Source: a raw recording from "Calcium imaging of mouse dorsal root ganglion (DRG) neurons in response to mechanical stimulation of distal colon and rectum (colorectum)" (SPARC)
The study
The authors image calcium in mouse dorsal root ganglia (DRG) kept ex vivo with the colorectum attached, to characterize how colorectal sensory neurons respond to mechanical and chemical stimuli and where they lie.

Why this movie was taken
It is one of many routine recordings across ganglia, mice and stimuli, not chosen for what it shows. It is the L1 DRG of a female, 18.2 weeks, saline group. VGLUT2 neurons express GCaMP6f (brighter when calcium rises); few serve the colon. The stimulus, inferred from the file name, is probably graded colorectal distension (15 to 60 mmHg); onset times are not recorded. Top: widefield fluorescence, reduced in size. Bottom: same field, aligned, each spot's rise over baseline relative to its surroundings (black none, white 4%), smoothed in space and time, one contrast throughout. It hides field-wide changes; focus shifts, movement or debris can light it up, and rings or crescents are probably dust. 175 frames, about 35 s (timed from this mouse's other recordings), one in 12 of 2100 kept, so brief events may be missed. Scale unknown.

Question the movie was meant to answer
Do any neurons in this ganglion change their calcium signal during the recording, and if so where and when?

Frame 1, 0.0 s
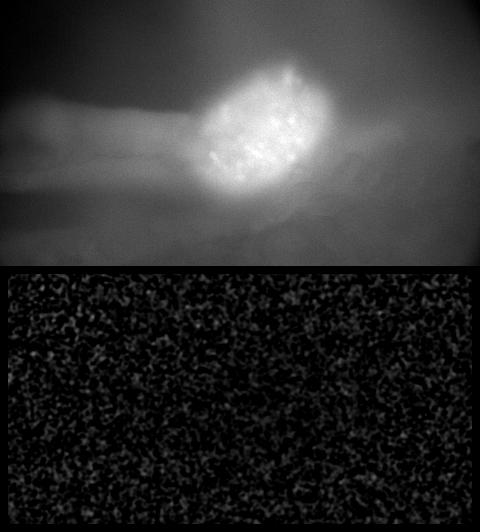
The L1 dorsal root ganglion holds the cell bodies of sensory neurons, each with one axon branch running to peripheral tissue and another to the spinal cord. Here the ganglion is the bright oval, packed with VGLUT2 neurons whose resting GCaMP6f makes it glow. Dimmer axon bundles leave from both ends, thicker on one side, but the frame cannot say which is nerve and which is root. The brighter grains inside are probably single somata or small clusters, differing in expression, depth or resting calcium, so brightness alone does not mark activity.

Distending the colorectum should stretch nerve endings in its wall and open mechanically gated channels. If the depolarization reaches threshold, spikes travel up the axon and can invade the soma, where voltage-gated channels admit calcium that GCaMP6f reports. In other work on such neurons, the signal rises quickly and decays over a second or more. Since few L1 neurons serve the colon, I would expect sparse responders, or none.

At this moment no neuron stands out as active: the change map shows the same faint speckle inside the ganglion as over surrounding tissue, which fits noise. The ganglion looks to be at rest, although a calcium rise shared by all cells would be hidden in this map.

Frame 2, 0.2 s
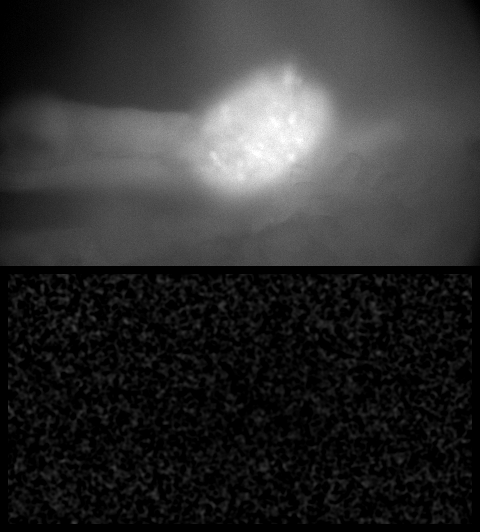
The ganglion stays quiet over these 0.2 s: no soma raises its calcium above the speckle, and the faint spots of the previous frame do not persist at the same places. That turnover supports reading them as noise, because a neuron that had fired would probably stay bright in one soma-sized patch for longer than this, given how slowly GCaMP6f signals in such cell bodies usually decay. The resting pattern of brighter and dimmer somata is also unchanged, as expected if it reflects differences in expression or depth.

The silence does not tell us whether the colon is being stretched yet. Either no stimulus has begun, or none of the visible VGLUT2 neurons is being driven hard enough for spikes to load its soma with detectable calcium. Small rises, such as from a single spike, could also lie below the noise.

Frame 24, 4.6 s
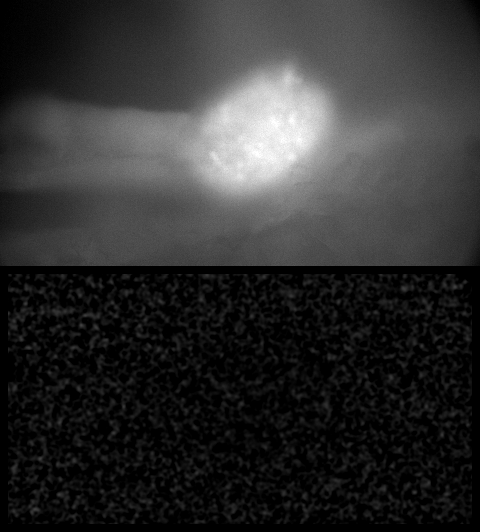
The ganglion remains quiet for these 4.4 s. No soma builds up a calcium signal, since every faint spot in the change map turns over between frames and none settles into a soma-sized patch over the ganglion. A neuron firing a sustained train, as stretch-sensitive colonic afferents often do during distension in other work, should accumulate calcium and stay bright across several of these frames, so the longer silence argues against strong, ongoing firing in the neurons in view. A short burst or a few spikes could still have been missed.

One refinement to the first note: the speckle looks, if anything, fainter over the ganglion than over the dim tissue, as expected where strong GCaMP6f emission lowers relative noise. A local rise of a few percent should therefore be detectable there. Probably the colon is not yet distended, or its few L1 afferents are below threshold or out of focus.

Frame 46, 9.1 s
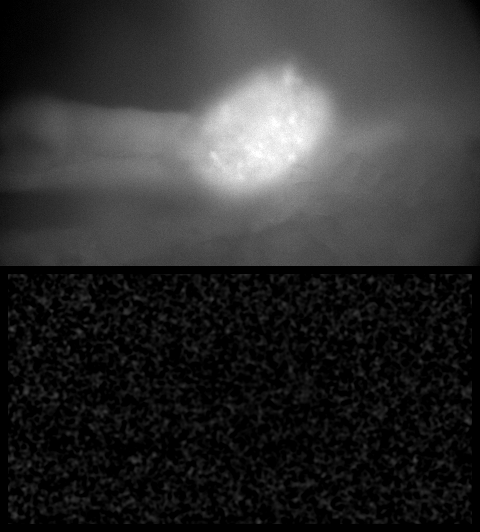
The ganglion stays quiet through 9.1 s. No soma holds a calcium rise above the flickering speckle, and the thicker axon bundle shows no sustained change either. A few faint spots lie together over the ganglion, on the side nearest the thinner bundle, but they are no brighter than the speckle elsewhere and were not building up beforehand. I would not count them as a response unless they grow and persist in one place.

The bundles say little about whether spikes are passing. Calcium entry along an axon is probably small and brief, and averaging over many silent fibres would hide a few active ones. The soma remains the more useful readout, and its silence fits either no distension yet or a pressure too low to drive the visible afferents. High-threshold colonic afferents, in other work, need stronger stretch, so this quiet period does not rule out responsive neurons here.

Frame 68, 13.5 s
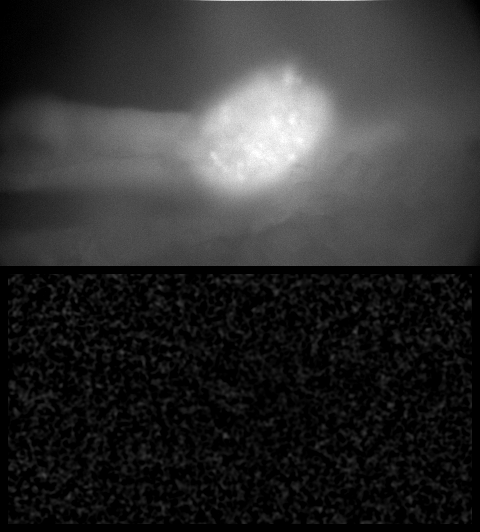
One soma in the ganglion is probably just starting to gain calcium, while the rest stay quiet to 13.5 s. A small dot over the ganglion near its thicker-bundle end brightens in one place over the last 0.4 s, from the speckle at 13.1 s to a rise of about 0.7%, two to three times the flicker elsewhere. That steady build-up at a fixed spot is what the first spikes of a train would give, each adding a little calcium through voltage-gated channels, although time smoothing blurs the exact onset. Such a small rise still has to last and fill a soma-sized patch before it counts as a neuron's response. The faint group of spots near the thinner bundle at 9.1 s, by contrast, did not grow or persist, so it was most likely noise.

The resting pattern of bright and dim somata also holds, arguing against strong, sustained calcium loading in any other visible neuron. That silence probably means that most colonic endings are unstretched or below threshold, or that the L1 afferents serving them are out of view. Because brief events can fall between kept frames and onset is unknown, the movie cannot separate these possibilities yet.

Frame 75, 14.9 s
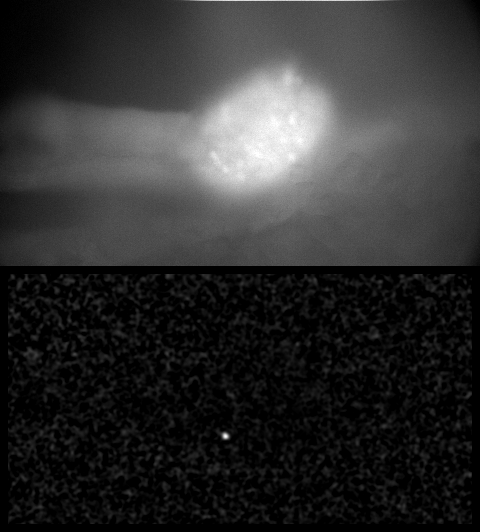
One neuron in the ganglion has now switched on. The faint dot flagged at 13.5 s, near the thicker-bundle end, was the foot of a real calcium rise. It stays in one place and climbs steadily until about 14.5 s, then holds through 14.9 s, far above the speckle. In the plain fluorescence, which the map's 4% limit does not affect, this soma levels off at about 5 to 6% above its resting brightness, so calcium entry and clearance have probably come close to balance.

A climb lasting about a second suggests a train of spikes invading the soma, each adding calcium through voltage-gated channels faster than pumps and buffers remove it, although temporal smoothing slows the apparent onset. In a related preparation from mouse colon, one spike's signal in these somata fades within 1 to 2 s and spikes above about 0.5 Hz begin to sum (PMC6513768). A tissue shift or focus change should light up many of the bright grains at once, yet the other somata stay dark, so a single active cell is the better reading.

This neuron could be a colonic afferent crossing threshold as pressure increases, but spontaneous firing or input from another organ would look the same without a known onset.

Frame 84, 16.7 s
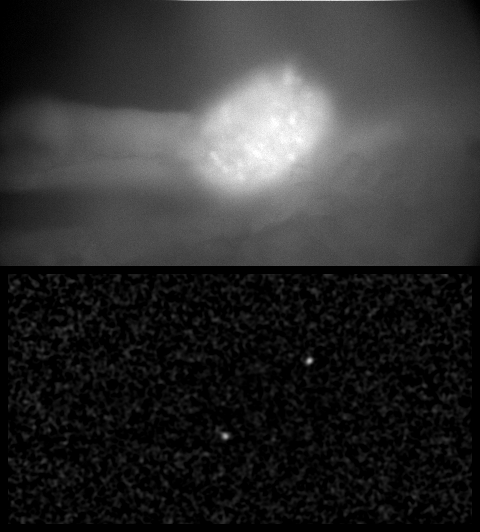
A second neuron has switched on while the first winds down. The first soma holds its high calcium until about 16.1 s, then dims through 16.5 and 16.7 s, though it is not back to baseline. Its firing has probably slowed or stopped, so pumps, mitochondria and buffers now clear calcium faster than spikes bring it in. The roughly two-second plateau fits a spike train better than a single spike.

The new soma lies toward the thinner-bundle end, across the ganglion. It is faint at 16.5 s and clearly brighter at 16.7 s, so its calcium is still climbing. Opposite changes in two distant cells argue against a shift in focus.

The first cell is unlikely to have excited the second, because sensory somata in these ganglia essentially lack synapses on one another. Rising colonic pressure could recruit endings with different thresholds, the first adapting, but independent spontaneous firing fits equally well.

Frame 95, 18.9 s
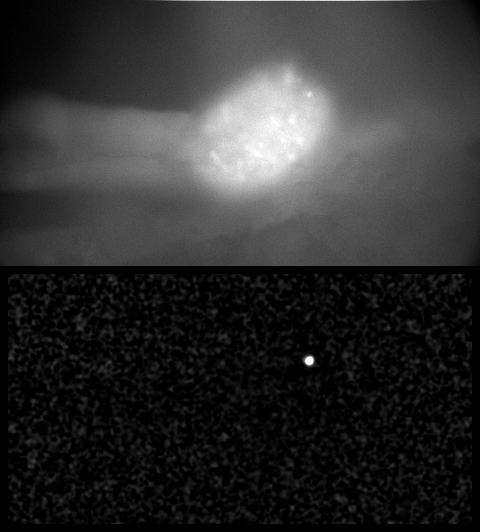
The second neuron is now strongly active while the first has almost returned to rest. Calcium in the second soma passes the map's 4% cap within about half a second and stays above it through 18.9 s. The cell also emerges as a distinct bright point in the plain fluorescence, where no soma stood out at 16.7 s. There it peaks near 18.5 s at about 19% over rest, against about 7% for the first cell, which never became obvious by eye. Holding calcium high for nearly two seconds probably takes continued spiking, though slow clearance after a dense burst could contribute. Glow from out-of-focus neighbours dilutes the percentage, so the true rise within this soma is probably greater.

The first neuron declines smoothly to a faint residue of about 0.5% by 18.5 s, roughly a seventh of its plateau, a little over two seconds after its fall began. That gradual return fits calcium extrusion and buffering after firing stopped, and argues against debris drifting away.

No third soma joins them, so activity remains sparse. Sequential recruitment by distension remains possible but unproven.

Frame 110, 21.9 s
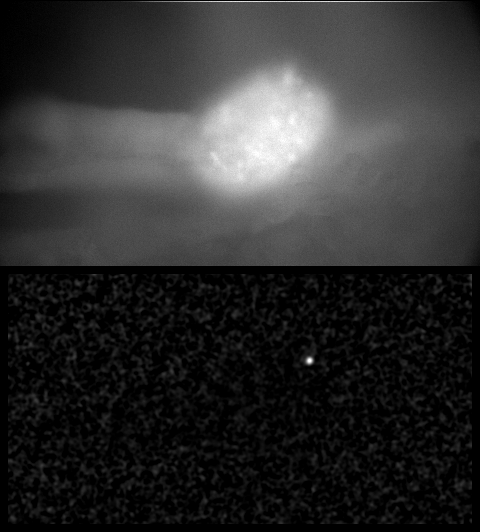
The second neuron is now clearing its calcium after the strong burst. Its bright patch shrinks from 18.9 s, the soma no longer stands out in the plain fluorescence by 21.9 s, and by 21.3 s its rise has fallen below the map's 4% cap. Firing has probably slowed or stopped, letting pumps, mitochondria and buffers outpace entry. The slow fall fits a larger calcium load than in the first cell, plus GCaMP6f's own decay.

The decline is not quite smooth: the soma looks brighter at 21.9 s than at 21.3 s, perhaps because a few new spikes added calcium. That needs further frames to confirm.

Near the thicker-bundle end, a faint spot persists from 18.9 to 19.9 s, strongest at 19.3 s, and is gone by 20.5 s. Its location suggests the first neuron firing briefly again, though a neighbour or noise is possible. Repeated short bursts would fit spontaneous firing as well as stretch.

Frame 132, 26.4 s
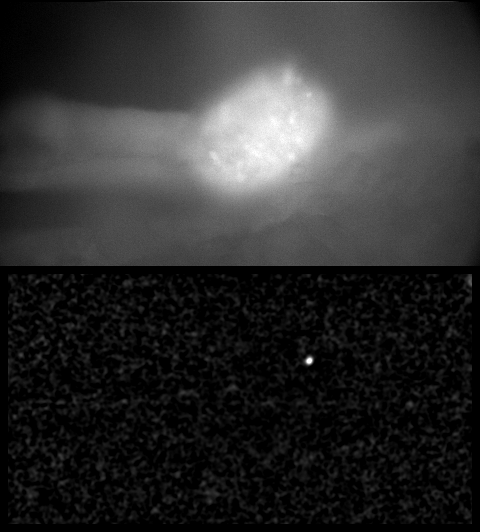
The second neuron has fired a new burst, so it is active repeatedly rather than once. Its calcium falls to about 1.5% in the change map by 22.5 to 22.7 s, low but still well above the speckle, then passes the 4% cap again by 23.3 s, and the soma reappears in the plain fluorescence, standing out most at 24.1 s. Such a rise within about 0.6 s probably means a dense spike train reloading the soma through voltage-gated channels before it had fully cleared the last load. The patch then shrinks, and the soma dims to about 6% over rest in the plain image near 25.9 s before recovering to nearly 10% by 26.3 s. That small rebound suggests that spiking continues at a lower, uneven rate, because slow clearance alone cannot raise calcium.

The fall at 22.7 s shows that the brightening at 21.9 s was at most a brief addition, not the start of this burst.

The first neuron stays dark and no third soma joins. Rhythmic wall contraction or stepped pressure could cause such repeats, but so could intrinsic bursting, and without stimulus times the movie cannot choose.

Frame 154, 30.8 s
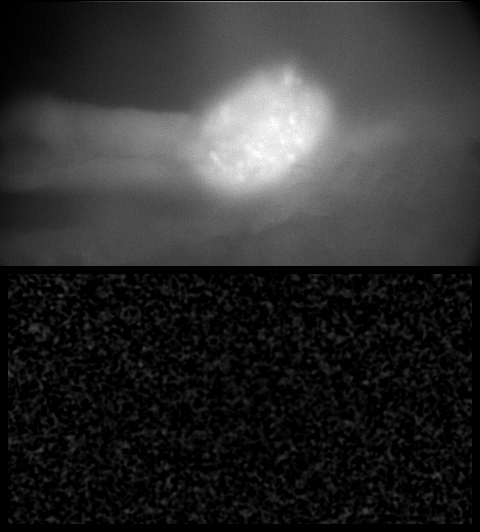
The second neuron fires one more burst and then falls silent. Its calcium drops well below the map's 4% cap by 27.2 s, climbs again by 27.8 s, and is strong at 28.6 s, when the soma shows again in the plain fluorescence. It then fades through 29.4 and 30.0 s and is lost in the speckle by 30.8 s.

These falls refine the earlier notes: the soma sheds most of its visible signal within about 0.8 s, twice, so slow clearance alone is unlikely to have kept it bright from 23.3 to 26.4 s. Continued or renewed spiking was probably reloading it, with pumps and buffers winning whenever firing paused.

The final silence could mean that stretch ended, the ending adapted, or an intrinsic burst sequence stopped. The irregular, repeated rises argue against a simple steady response to constant pressure, but contractions of the colon wall could modulate one. The first neuron stays dark and no third responds.

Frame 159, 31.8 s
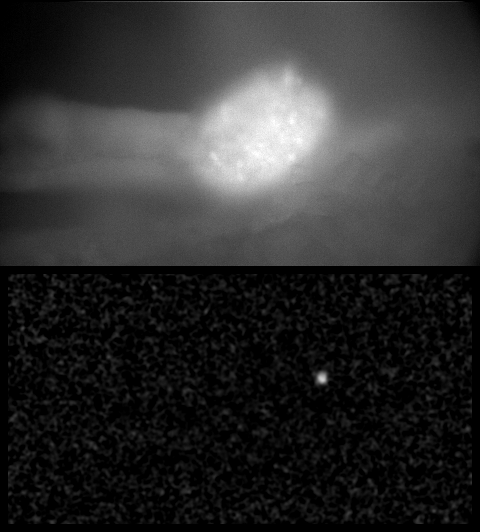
A third neuron has switched on while the second stays silent. The new soma lies near the same edge of the ganglion but closer to the thinner bundle, two to three soma-patch widths from the second cell, whose own site stays at resting level throughout. The third soma is lost in the speckle until about 31.2 s, emerges at about 1% at 31.4 s, and climbs steadily to nearly 3% at 31.8 s, perhaps still rising. Spikes are probably bringing calcium in through voltage-gated channels faster than the cell clears it. Its patch is broader than either earlier soma, which suggests a larger cell or one lying deeper and slightly out of focus.

The second cell's three rises therefore began near 16.4, 22.8 and 27.4 s, with no fourth so far, and its signal was gone before the third cell started. That order gives no sign that one soma drove the other, as expected for sensory neurons that essentially lack synapses on each other in the ganglion. Recruitment of an ending with a higher threshold, a response to falling pressure, or independent spontaneous firing could each bring in this cell now. The first neuron stays dark, and no other soma rises above the speckle.

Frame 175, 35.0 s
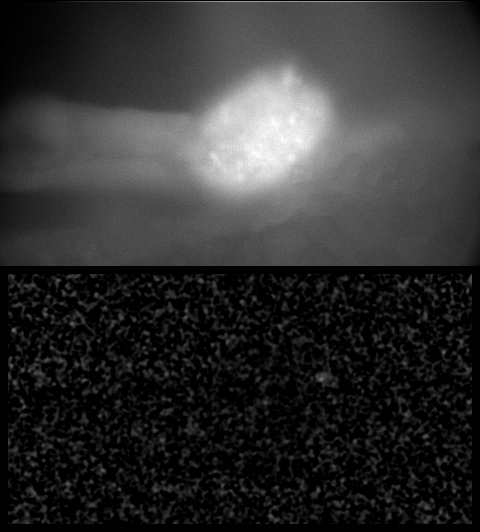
The third neuron completes the rising part of one calcium response and is still recovering as the recording ends. Its soma reaches the map's 4% limit by about 32.4 s and stays near it until 33.8 s, with a rise of about 7% in the plain fluorescence. It then falls through 34.0 and 34.4 s to a ragged patch of a little over 1% at 35.0 s, still in the same place, where the stronger speckle everywhere probably reflects less time smoothing at the movie's end. Spikes probably kept calcium entry ahead of clearance for about two seconds, then slowed or stopped, letting pumps and buffers win. A fall lasting more than a second fits the 1 to 2 s return reported for GCaMP6f in such somata (PMC6513768).

The first and second neurons stay at rest throughout. So three neurons responded: one near the thicker bundle, clearly from about 13.5 to 18 s; one at the opposite edge, in three bursts from 16.5 to about 30 s; and this neighbour of the second, from 31.4 s. The rest show no clear local rise. Such sparse activity would suit rare colonic afferents, but without stimulus times or proof of their target, spontaneous firing remains possible.

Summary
VGLUT2 sensory neurons in this L1 ganglion have peripheral endings that turn stretch or chemical stimuli into spikes. When spikes invade the soma, voltage-gated channels admit calcium, GCaMP6f brightens, and pumps and buffers then restore rest. No soma showed a clear rise until about 13.5 s. One neuron near the thicker axon bundle then rose by about 7% in the plain fluorescence, held from 14.5 to 16.1 s, and faded by about 18.5 s, with a possible small second rise near 19.3 s. A second, at the opposite edge, fired three bursts with onsets near 16.4, 22.8 and 27.4 s, reaching about 19%, 17% and 11%, and was silent from 30.8 s. A third, nearer the thinner bundle and two to three soma-patch widths from the second, rose from 31.4 s to about 7% and was still recovering at 35.0 s.

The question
Yes: three neurons changed their calcium signal, at different places and largely different times. The frame at 16.7 s shows the first two at once, on opposite sides of the ganglion; 26.4 s shows the second, also visible in plain fluorescence; 31.8 s shows the third with the second dark. The frames at 0.0 and 9.1 s show the quiet ganglion beforehand. Ganglion movement of less than a pixel does not explain the rises, because each is confined to one soma-sized spot. Brief, deep or shared rises could be missed. What drove the cells is not shown: stimulus onset and each neuron's target are unknown.

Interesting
1. The ganglion itself may report the stimulus. It shifts sideways by well under a tenth of a soma's width, with almost the same time course in this mouse's other distension recording (correlation about 0.8) and not in its two shear recordings. The shift begins near 12 s, reverses near 25 s and recovers from about 30 s. If the filling colon tugs on the nerve, the first two neurons fired during distension and the third after it. This is a guess with low confidence; logging pressure alongside the images would test it.

2. The same sites are active in other recordings from this mouse, but not reproducibly. In the shear recording at the same focal level the first and third fired while the second stayed silent. At another focal level, the second was already active when a shear recording began, and in a distension recording showed only a weak rise near 34 s. Splanchnic colonic afferents, the kind expected at L1, lack the class that answers both stretch and mucosal stroking (PMC6288476), so irregular spontaneous firing or another organ's input is at least as likely as colonic drive. Confidence is moderate; repeated identical steps, a no-stimulus recording and lidocaine on the nerve would separate these.

3. The second neuron's three bursts begin 4.5 to 6.5 s apart. The same kind of preparation was distended in four 5-s steps and bathed in nifedipine, which relaxes gut muscle (PMC6513768). If that held here, contractions of the colon wall are a less likely pacemaker than pressure steps or intrinsic bursting. Confidence is low with three bursts; shifting the step length should shift the bursts if pressure paces them.

